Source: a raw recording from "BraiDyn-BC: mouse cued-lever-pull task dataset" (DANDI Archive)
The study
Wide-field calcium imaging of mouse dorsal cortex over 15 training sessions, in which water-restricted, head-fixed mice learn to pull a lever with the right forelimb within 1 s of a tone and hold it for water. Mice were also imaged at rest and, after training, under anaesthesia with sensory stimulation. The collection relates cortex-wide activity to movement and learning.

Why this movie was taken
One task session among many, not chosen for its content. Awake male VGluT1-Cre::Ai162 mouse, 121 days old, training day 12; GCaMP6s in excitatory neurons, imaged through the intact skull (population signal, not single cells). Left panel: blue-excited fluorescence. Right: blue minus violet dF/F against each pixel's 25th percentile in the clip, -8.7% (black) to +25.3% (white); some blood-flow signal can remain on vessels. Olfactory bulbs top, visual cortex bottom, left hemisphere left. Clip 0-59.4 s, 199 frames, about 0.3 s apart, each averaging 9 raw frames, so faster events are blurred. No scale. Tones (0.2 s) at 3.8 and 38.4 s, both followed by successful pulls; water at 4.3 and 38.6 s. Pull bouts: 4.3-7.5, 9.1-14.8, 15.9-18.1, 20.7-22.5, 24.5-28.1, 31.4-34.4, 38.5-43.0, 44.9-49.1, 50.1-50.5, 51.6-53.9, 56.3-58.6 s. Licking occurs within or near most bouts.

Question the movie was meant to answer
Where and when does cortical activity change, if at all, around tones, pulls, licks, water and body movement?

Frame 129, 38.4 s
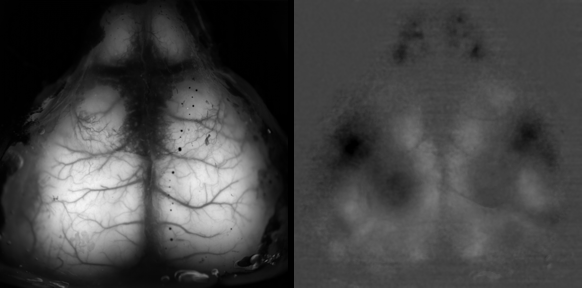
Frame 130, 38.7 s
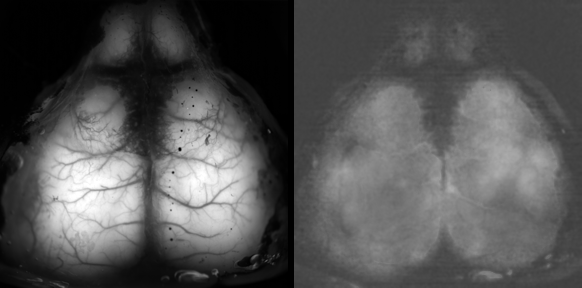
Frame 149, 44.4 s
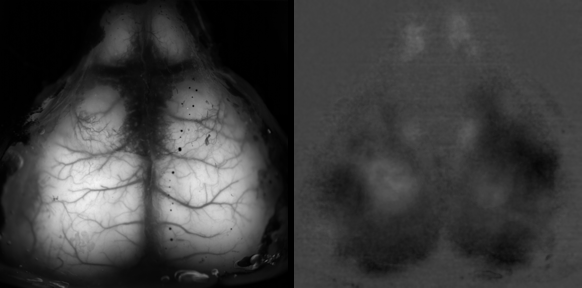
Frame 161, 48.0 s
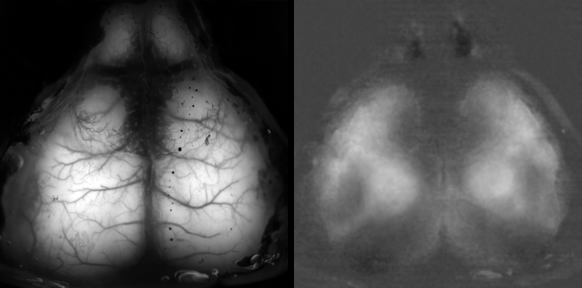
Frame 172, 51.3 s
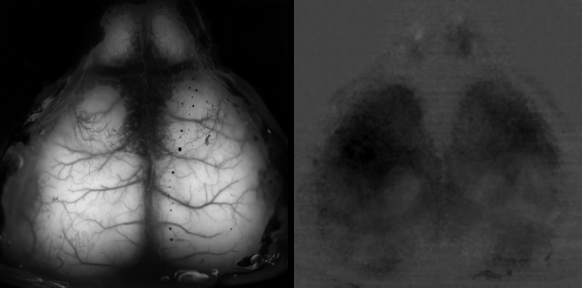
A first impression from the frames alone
Limb cortex is held low while a frontal-whisker-midline network is active, whether or not a pull follows at once. Frames show: nearly the same map recurs at 37.2 and 55.8 s, with a related one at 20.1 s and a weaker one at 3.3 s. Medial frontal cortex and the midline strip are up, generally with barrel patches, while a limb-to-anterolateral band is below reference. At 37.2 s no pull follows for 1.3 s; at 55.8 s one starts within 0.5 s. The notes report limb cortex deepening from 55.2 to 55.5 s as the frontal foci emerge, so this is more than late recruitment. The medial frontal zones show the converse, turning into dim ovals while limb cortex is active (6.6, 42.3, 54.3 s). Established: motor preparation can involve suppression of movement-related output. Inference: the pattern may be a preparatory or withholding state with suppressed limb cortex, and the release of that suppression could mark commitment to pull. Whisking while immobile, or delayed blood absorption after the previous bout, are alternatives.

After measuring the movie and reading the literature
Limb cortex already quiet before frontal cortex revives
In one clip from one mouse, limb areas of cortex look switched off while frontal, midline and whisker areas are active between lever pulls, but in three of four such episodes limb activity had already reached its lowest point before the frontal rise, so active suppression is not shown.

What could not be tested comes first: no spiking, interneuron, inactivation or face-video data were available, so suppression, its source and whisking are untested.

In four episodes of one clip from one mouse, medial frontal cortex (presumed M2) and the midline strip brighten between pulls, often with barrel patches, while limb and anterolateral cortex are dark. The map is bilateral and recurrent: frames 125 and 187 correlate at 0.76, and 0.67 in blue alone.

Does frontal activation push limb cortex down? Mostly the timing is wrong. After a bout nearly all areas fall. In 3 of 4 episodes limb reaches its minimum before the main M2 rise. The deepening noted at 55.2-55.5 s ends a fall begun at 54.0 s, when M2 had barely moved; as M2 jumps, limb rises 2.5%. In eight quiet M2 rises limb rose in seven and fell in one; in blue it rose in seven of nine and fell in none. The gap at 22.5-24.5 s reaches the same limb minimum without the map.

Evidence the other way: in the first episode limb falls while M2 rises (2.1-2.7 s), its corrected minimum following the M2 peak. Anterolateral cortex falls 2.2% at 55.8 s, and limb falls as M2 ticks up at 44.1 s. A looser choice of trough makes 32% of pixels lower during the map, against 2.4% with a strict one. Time since bout alone explains only 13-20% of quiet limb variance. An injected 3% limb loss was not statistically separable, so weak inhibition could hide under a shared rise.

Processing contributes. At 37.2 s limb is -4.1% corrected but -0.7% in blue; the 55.8 s map persists in blue. 'Below reference' means below each pixel's 25th percentile in a clip where the mouse pulls about half the time. Averaging to 0.3 s and slow GCaMP6s decay blur order within a frame and could hide brief inhibition; a 59 s excerpt holds four episodes. Black clipping truncates anterolateral troughs.

In five other movies the map is weak in one, marginal in two and without low limb in two. Limb rises with M2 on average in four and is about flat in other2.

I favour uneven recovery from a shared low: M2, midline and barrel regain activity while limb cortex, lacking movement, stays low. The cause is inferred. Whether the map marks commitment cannot be told, since pulls follow every gap within 4.1 s.

The nearest opened paper, Mitelut et al., reports a negative phase before self-initiated lever pulls with limb cortex most informative. Esmaeili et al. show genuine tongue-jaw suppression. What remains new is only this map in one clip.

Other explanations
1) Active suppression of limb cortex by a preparatory/withholding network (about 10-15%). Decisive tests (spiking, interneurons, inactivation) could not be run. For: 2.1-2.7 s event in corrected and blue, AL fall at 55.8 s, bilateral map, precedent in tongue-jaw cortex (PMC8285666). Against: order in 3 of 4 episodes, limb up in 7 of 8 rises, equal limb minimum (-7.7%) without the map at 24.0 s, mean limb fall in at most 1 of 5 other movies and tiny there. Sensitivity: the same measure finds falls >1% in M2, limb or AL at 3-4 of 22 V1 rises, but an injected -3% limb change gave 4 of 8 falls and no significant drop (p 0.68), so weak suppression would be missed.
2) Blood-flow correction: contributor at 37.2 s; sole cause unlikely (about 5%), since 55.8 s persists in blue.
3) Whisking while immobile: compatible with the main account; no face video. Barrel rises with M2 at 55.8 s but after M2 at 36.9-37.2 s.
4) Commitment/release marker: cannot tell. Map peaks precede pulls by 0.4-2.5 s, but inter-bout gaps last only 1.0-4.1 s, so a pull always follows soon.

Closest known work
Nearest: PMC9671502 (opened; Mitelut 2022), self-initiated lever pulls, wide-field. Same: a negative phase beginning about 5 s before pulls after lockout, fewer body movements beforehand, limb cortex most informative, oscillations enforced by repeated pulls. Differs/left as new: in passages read, no simultaneous M2-midline-barrel rise with low limb; what remains is that map in one clip.
PMC8285666 (opened; Esmaeili 2021): reduction of tongue-jaw cortex coincident with secondary motor excitation, shown in calcium and spikes, with optogenetic causality for withholding licks. Differs: cue-evoked, orofacial, relative to pre-stimulus baseline.
PMC12307678 (opened): source; post-pull M2 versus limb time courses only.
PMC12871110 (opened): cortical motifs before spontaneous forepaw movement; no limb suppression in passages read.
PMC8186564 (abstract only): premotor recruitment before choice.

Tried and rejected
Template r >0.5 after mean removal: also picks ordinary troughs (frames 66, 121-122), and mean removal itself creates opposition. Map-minus-trough contrast: result changes with trough definition. Regression of quiet limb on time since bout plus M2: M2 coefficient positive, 1.1 (AL 1.05), R2 0.44 and 0.58, the opposite of suppression. Rise-triggered result held across thresholds and windows, corrected and blue, in the main clip (output for other6 was cut off). Minimum-order test in other mice is uninformative: in other3 and other5 M2 had often been high earlier in the gap, left over from other events. Other mice were registered by outline only (r 0.95-0.96; same mouse 0.99), so ROIs are approximate.

